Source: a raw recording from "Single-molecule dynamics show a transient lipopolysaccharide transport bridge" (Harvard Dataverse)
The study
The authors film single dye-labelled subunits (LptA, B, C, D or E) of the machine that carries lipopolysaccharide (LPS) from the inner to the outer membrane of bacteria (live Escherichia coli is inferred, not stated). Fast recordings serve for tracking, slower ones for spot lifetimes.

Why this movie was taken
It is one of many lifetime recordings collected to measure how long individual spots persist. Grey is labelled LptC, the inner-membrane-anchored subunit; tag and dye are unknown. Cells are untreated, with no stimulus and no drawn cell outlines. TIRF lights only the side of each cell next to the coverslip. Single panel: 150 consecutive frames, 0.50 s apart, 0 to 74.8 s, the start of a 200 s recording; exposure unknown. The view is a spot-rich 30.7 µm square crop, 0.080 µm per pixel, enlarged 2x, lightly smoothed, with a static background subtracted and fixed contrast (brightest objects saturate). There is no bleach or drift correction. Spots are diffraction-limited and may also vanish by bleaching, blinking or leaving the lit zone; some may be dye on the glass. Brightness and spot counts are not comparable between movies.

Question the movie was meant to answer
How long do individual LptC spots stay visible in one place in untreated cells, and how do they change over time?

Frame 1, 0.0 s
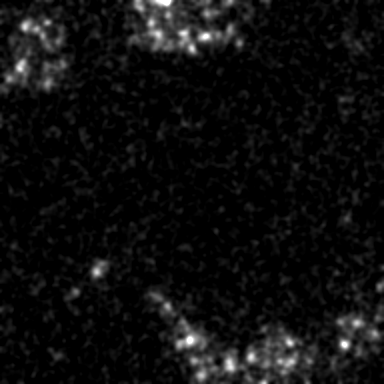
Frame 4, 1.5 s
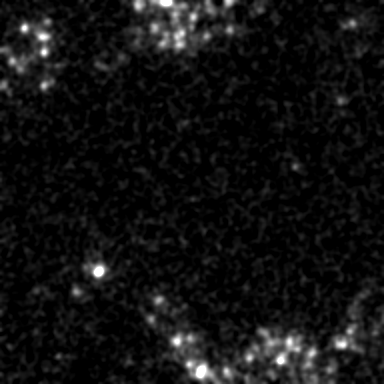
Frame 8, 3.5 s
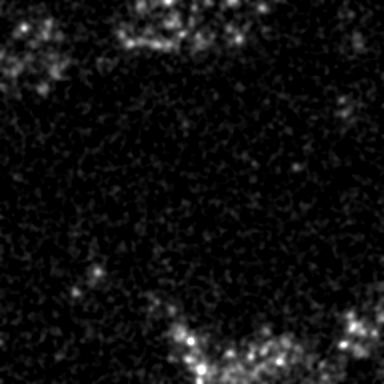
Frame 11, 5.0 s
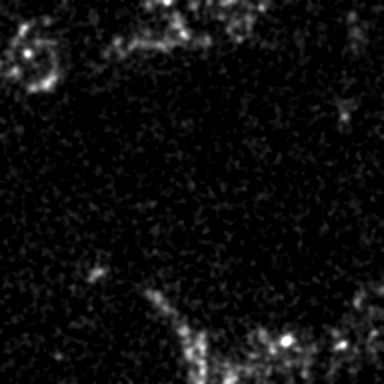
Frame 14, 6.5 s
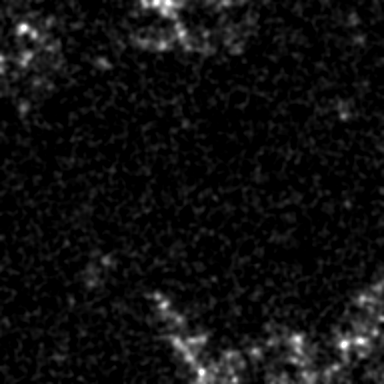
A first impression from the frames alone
The site of a 10 s LptC hold was bright earlier and is bright again later. In the close-ups, bright compact LptC signal lies within roughly 0.3-0.4 µm of one place at 0-2 s, 5 s, 10.0 s, 31.6-40.2 s, 53.2-57.2 s and 65.8 s. At other times the place is hazy or dark. The notes treat the 30.6-41 s hold as one arrival and departure. If the returns exceed chance, LptC is reusing a fixed site, as an outer-membrane LptD/LptE partner or cluster would allow. From other work, many outer-membrane proteins move little and can cluster, so successive inner-membrane LptC molecules could dock at one lasting partner. Against this, the group is crowded, the signal may follow a narrow contact line, and I read positions by eye from sampled frames.

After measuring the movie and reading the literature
Repeat LptC brightness at one site is ordinary
A labelled transport protein stopped at one spot in a bacterium for about 10 seconds, and light was seen near there before and after, but similarly bright places in most of the other cells compared show at least as many visits, so a fixed docking site is not shown.

The test that would decide this, LptD in a second colour with a membrane dye, cannot be run on these data, and the remaining 250 frames are not supplied. What follows is one site in one cell.

LptC sits in the inner membrane and should slow down when it joins a bridge to LptD in the outer membrane. The first reader saw that the place of one 10 s LptC stop was bright at other times and asked whether LptC re-uses a docking site.

The stop is real: one compact spot appears abruptly at 30.6 s, stays put for 21 frames and vanishes abruptly. Bright signal occurs within 0.35 um in 50 of 150 frames, in 7 bouts, although the 53-57 s signal is mostly about 0.4 um away.

The number of visits is ordinary. With the hold left out, the site has 6 bouts; points of equal haze in 10 other cells have a median of 6, and 8 of the 10 cells contain a point with at least as many. Visits peak broadly in the half of the cell where haze is also stronger, and signal moves along the cell between visits. Lighting, contact or density could each cause that; none was tested.

Three measurements lean the other way. The site is bright for more of the time than 96% of matched points, though 4 of 10 cells have such a point. In this cell all 3 hold pairs lie within 0.32 um (p=0.034), but closer pairing is not above chance (p=0.11 and 0.25). Thresholds fitted afterwards give p=0.004-0.011. The cell was picked because it looked like this, and no correction was made for that. The test finds 4 planted returns but cannot settle 2.

Across the movie there is an excess of same-place holds (p=0.008-0.021), but of 9 testable cells only one, in the neighbouring chain, shows it clearly; without it p=0.23-0.85. None of 5 other movies shows an excess over this null, with low power.

The data handling could produce the impression. TIRF flattens packed cells into one plane, long exposures and smoothing blur moving molecules, fixed contrast saturates, the clip is the first 150 of 400 frames, and the reader saw only sampled frames. The on and off steps of the hold itself are not explained that way.

Nearest opened paper: TolA confined through colicin E9 (PMC5852019). The source could not be opened, so novelty cannot be claimed.

Verdict: a genuine hold; re-use of its site is not shown.

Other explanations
(1) Lasting partner or domain (LptDE or an outer-membrane cluster) re-used by LptC: about 12%. For: the three measurements listed as against above, plus a 0.10 um match of the last hold. Against: visit number ordinary; no excess at 1.5-2.5 px in this cell; no excess in 5 other movies. Its decisive tests, a second-colour LptD and a membrane dye, and frames 151-400, are not available. Power check: 4 added returns at the site are found (14 pairs within 1.5 px, 0.9 expected, 0 of 400 draws) and 4 scattered holds are not; 2 returns cannot be settled.
(2) One molecule that wanders or blinks and comes back without a site: about 10%; the kymograph suggests shuttling; offsets of 0.1-0.4 um fit blinking in place poorly.
(3) Dye on the glass: under 2%; an off-cell spot at (57.5,356) is steady, then lost once at frame 92, unlike this site.
(4) Drift: excluded, at most 0.3 px.

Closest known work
Nearest opened: PMC5852019. Inner-membrane TolA, normally mobile, becomes confined and clustered like outer-membrane proteins when colicin E9 couples the membranes. Same idea, that an outer-membrane partner places an inner-membrane protein; differs in protein, needs colicin, and the passages read do not test successive returns. 
PMC5147803 (opened): TonB and FepA confined to about 0.27 and 0.18 um radii; similar scale, other proteins, no revisit test in the passages read.
PMC8727689 (opened): LptA recruitment depends on docking sites; biochemistry. PMC11458178, PMC12498426 (opened): LptB2FGC biochemistry, cite the source.
PMC10842706 (source, could not be opened). PMC6054660 (not opened; abstract): outer-membrane protein islands.
Left as new: nothing established; LptC site re-use was not found in print, but the source is unread and the effect is not shown here.

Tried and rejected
Uniform-in-cell null: strong excess in the main movie (p 0-0.002) and some in others; rejected because it ignores where signal is visible. First detection null contained leftovers of holds; repeated with a cleaned pool. Removing small cores alone did not remove the main-movie excess (p 0.022-0.048); removing the site's own cell left p 0.047-0.061, removing (166,308) left p 0.23-0.85. Cell outlines come from the temporal SD image and may merge or split cells. The apparent glass-spot return in a check was a tracking break of a steady spot. Sites (257,358) and (186,338) were traced and have other hold times.

